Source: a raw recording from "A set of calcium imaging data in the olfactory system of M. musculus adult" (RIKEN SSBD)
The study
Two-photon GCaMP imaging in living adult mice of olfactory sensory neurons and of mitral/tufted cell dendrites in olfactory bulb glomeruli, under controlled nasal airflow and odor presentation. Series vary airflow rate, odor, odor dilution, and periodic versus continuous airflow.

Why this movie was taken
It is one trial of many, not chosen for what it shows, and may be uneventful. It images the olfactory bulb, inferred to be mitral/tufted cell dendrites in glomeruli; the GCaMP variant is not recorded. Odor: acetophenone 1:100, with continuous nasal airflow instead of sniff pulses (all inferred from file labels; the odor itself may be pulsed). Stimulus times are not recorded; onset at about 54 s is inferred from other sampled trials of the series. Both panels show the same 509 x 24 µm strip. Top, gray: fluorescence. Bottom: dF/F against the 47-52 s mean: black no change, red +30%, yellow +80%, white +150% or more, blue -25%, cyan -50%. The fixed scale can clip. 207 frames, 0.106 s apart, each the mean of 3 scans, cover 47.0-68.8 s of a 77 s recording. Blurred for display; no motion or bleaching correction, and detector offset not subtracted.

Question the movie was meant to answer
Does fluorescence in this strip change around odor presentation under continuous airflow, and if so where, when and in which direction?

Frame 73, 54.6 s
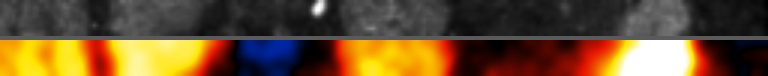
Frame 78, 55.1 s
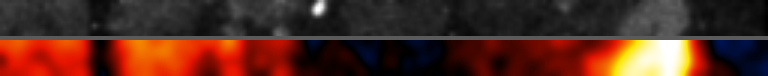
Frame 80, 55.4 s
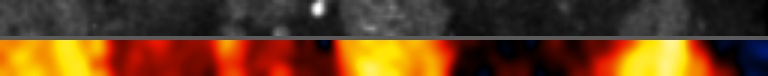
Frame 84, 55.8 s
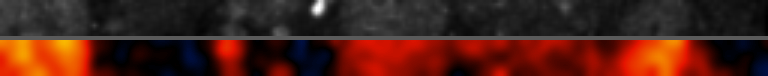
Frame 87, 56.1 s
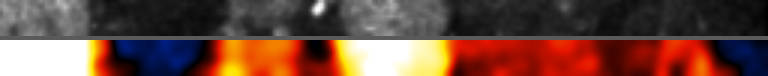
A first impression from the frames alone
A regular 0.6 s beat under airflow labelled continuous. Seen: ten bursts, about 0.6 s apart after a slightly early first volley, with little loss of amplitude. Known: bulb output is normally paced by sniff-locked sensory input, and tufted-cell networks can also burst. Inference: a pacer acts although the imposed rhythm should be absent. Residual breathing pressure, tracheal or tissue pulsation, pulsed odor or a network rhythm are candidates. The regularity across separate glomeruli favours a shared input.

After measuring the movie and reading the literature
A steady 0.6-second beat during odor
In one recording from a mouse smelling an odor under airflow labelled continuous, six of eight measured spots of its olfactory bulb pulsed on one 0.60-second clock so regular that an outside driver such as pulsed air or odor is the likeliest cause, although no record of the air or odor was available to prove it.

The cause could not be tested directly: there is no flow, odor-valve or breathing record and no second movie.

The beat itself is real. During one odor presentation, six of eight measured bulb regions burst ten times, every 0.60 s. Two others, the suppressed and far glomeruli, fire one large volley and then show at most a weak ripple. From the fourth burst on, spacing scatters by 4-8 ms; in four of six regions that is no more than a perfect clock would show after this sampling and noise, and in the other two it is slightly more. The first reader's 'little loss of amplitude' holds for the near-end and mid glomeruli but not everywhere: the far-right strip and the zone decline.

Could processing make it? The movie averages three scans, is blurred and is shown through a gamma curve. These change sizes, not a selective rhythm with region-specific phase. Aliasing of a faster rhythm is unlikely after averaging but untested. Tissue moves at 2.0 and 3.9 Hz, not 1.67 Hz, before and after odor. If that is breathing, breathing is not the pacer; it could be aliased heartbeat, so breathing stays possible.

The first reader inferred a pacer acting although imposed rhythm should be absent. A shared pacer is supported in six of eight regions. That imposed rhythm should be absent rests on an inferred label; the record itself says odor may be pulsed.

A trace of the same rhythm without odor is only suggestive. In the restless patch, the combined odor-free stretches peak at 1.670 Hz near the odor beat's phase. Yet only one of eight regions passes the phase test (p = 0.013, about 0.10 corrected), two more are near 0.08, five are not close, and 1.48 Hz is more coherent in that patch. It cannot carry the argument.

What remains is the timing. Clock-like spacing shared by six regions, with most first volleys early as if odor arrived mid-cycle, is most simply pulsed or imperfectly steady flow, or a misread label (about 63%). A bulb-made rhythm (about 17%) gains from one glomerulus drifting 60 ms, though adaptation could delay a driven response.

Nearest opened paper: in rats, rhythmic clean airflow imposed a slow bulb rhythm and continuous airflow never did (PMC3027679), without odor. In mice, artificial inhalation of odor gives transients on a sustained signal (PMC8578712). What would be new is a beat under truly steady flow, and steadiness is not shown. The probable source, Iwata and colleagues 2017, could not be read. A valve log or one periodic-flow trial with a 0.6 s cycle would settle it. Most likely this is ordinary stimulus-paced activity.

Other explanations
1. Network rhythm of tufted cells and inhibition, switched on by odor (about 17%). For: no visible beat before odor in most regions, region-specific phase, 60 ms drift in mid, opposite-signed early timing residuals in patch/strip and the others. Against: clock-like 4-8 ms scatter and one period in 6 of 6 beating regions. 2. The animal's breathing reaching the nose or tissue (about 14%). For: 1.67 Hz is a plausible anesthetized rate and breathing can be regular (established knowledge). Against: motion peaks at 2.0 and 3.9 Hz, not 1.67 Hz. That motion could be aliased heartbeat (7.45 and 5.6 Hz at 9.45 frames/s), so breathing is weakened, not excluded. 3. Odor pulses alone with steady air is one form of the best explanation; since the odor-free trace is only suggestive, nothing here separates it from pulsatile air. 4. Motion, gain, illumination or display artefact (about 3%): selectivity and distinct phases argue against it. 5. Aliasing of a fast oscillation (about 3%): strongly reduced by three-scan averaging and slow indicator kinetics (inference, not tested).

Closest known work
Nearest opened: PMC3027679 (passages): anesthetized rat, nasal flow uncoupled from breathing; rhythmic clean air imposes a slow bulb LFP rhythm, continuous clean air never did at any rate (27 trials, three rats). Differs: rat, LFP, no odor in the continuous test. Left as new: only that a strong beat appears with odor under flow labelled continuous, and that label is unverified. PMC8578712 (passages): mouse, 2 Hz artificial inhalation of odor gives inhalation-linked transients on a sustained OSN calcium signal, the shape seen here; other cell type, known pacing. PMC6597857 (passages): artificial inhalation at 0.25 Hz, cell-type-specific timing in mitral/tufted cells. PMC7378796 (passages): sniff-locking in sensory and projection neurons; cites Iwata 2017. PMC12506969 (passages): cites Iwata 2017 for glomerulus-specific sniff-induced oscillation. PMC8127944 (passages): mentions coupling of mitral/tufted cells to odor pulses (Dasgupta 2020). PMC9145233 and PMC6596515 tried, not in the open collection. PMC10957668 and PMC7485133 opened for matching words, none found.

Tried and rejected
A clock shown to run through odor-free time: first claimed, then weakened. Only 1 of 8 regions passes the phase test, it fails correction for eight regions, and 1.48 Hz is more coherent in the patch. Separate patch spectra peak at 1.60 Hz before and 1.74 Hz after odor, both compatible with 1.67 in such short windows; patch phase wanders up to 0.23-0.25 cycle. Other regions have other odor-free peaks: mid 1.10 Hz (p = 0.007), zone 1.31 Hz (p = 0.045). Near-end alone has no convincing pre-odor peak (p 0.19). Repeated frames and saturation excluded; whole-field motion rejected as source. Phase correlation failed on a library argument and was replaced by a least-squares shift with a synthetic control. An injected 1% beat was recovered as 0.013, 2% as 0.021, 5% as 0.049, so a 1% trace is near the noise. Tests not possible: hardware log, respiration record, periodic-flow trial, second movie.

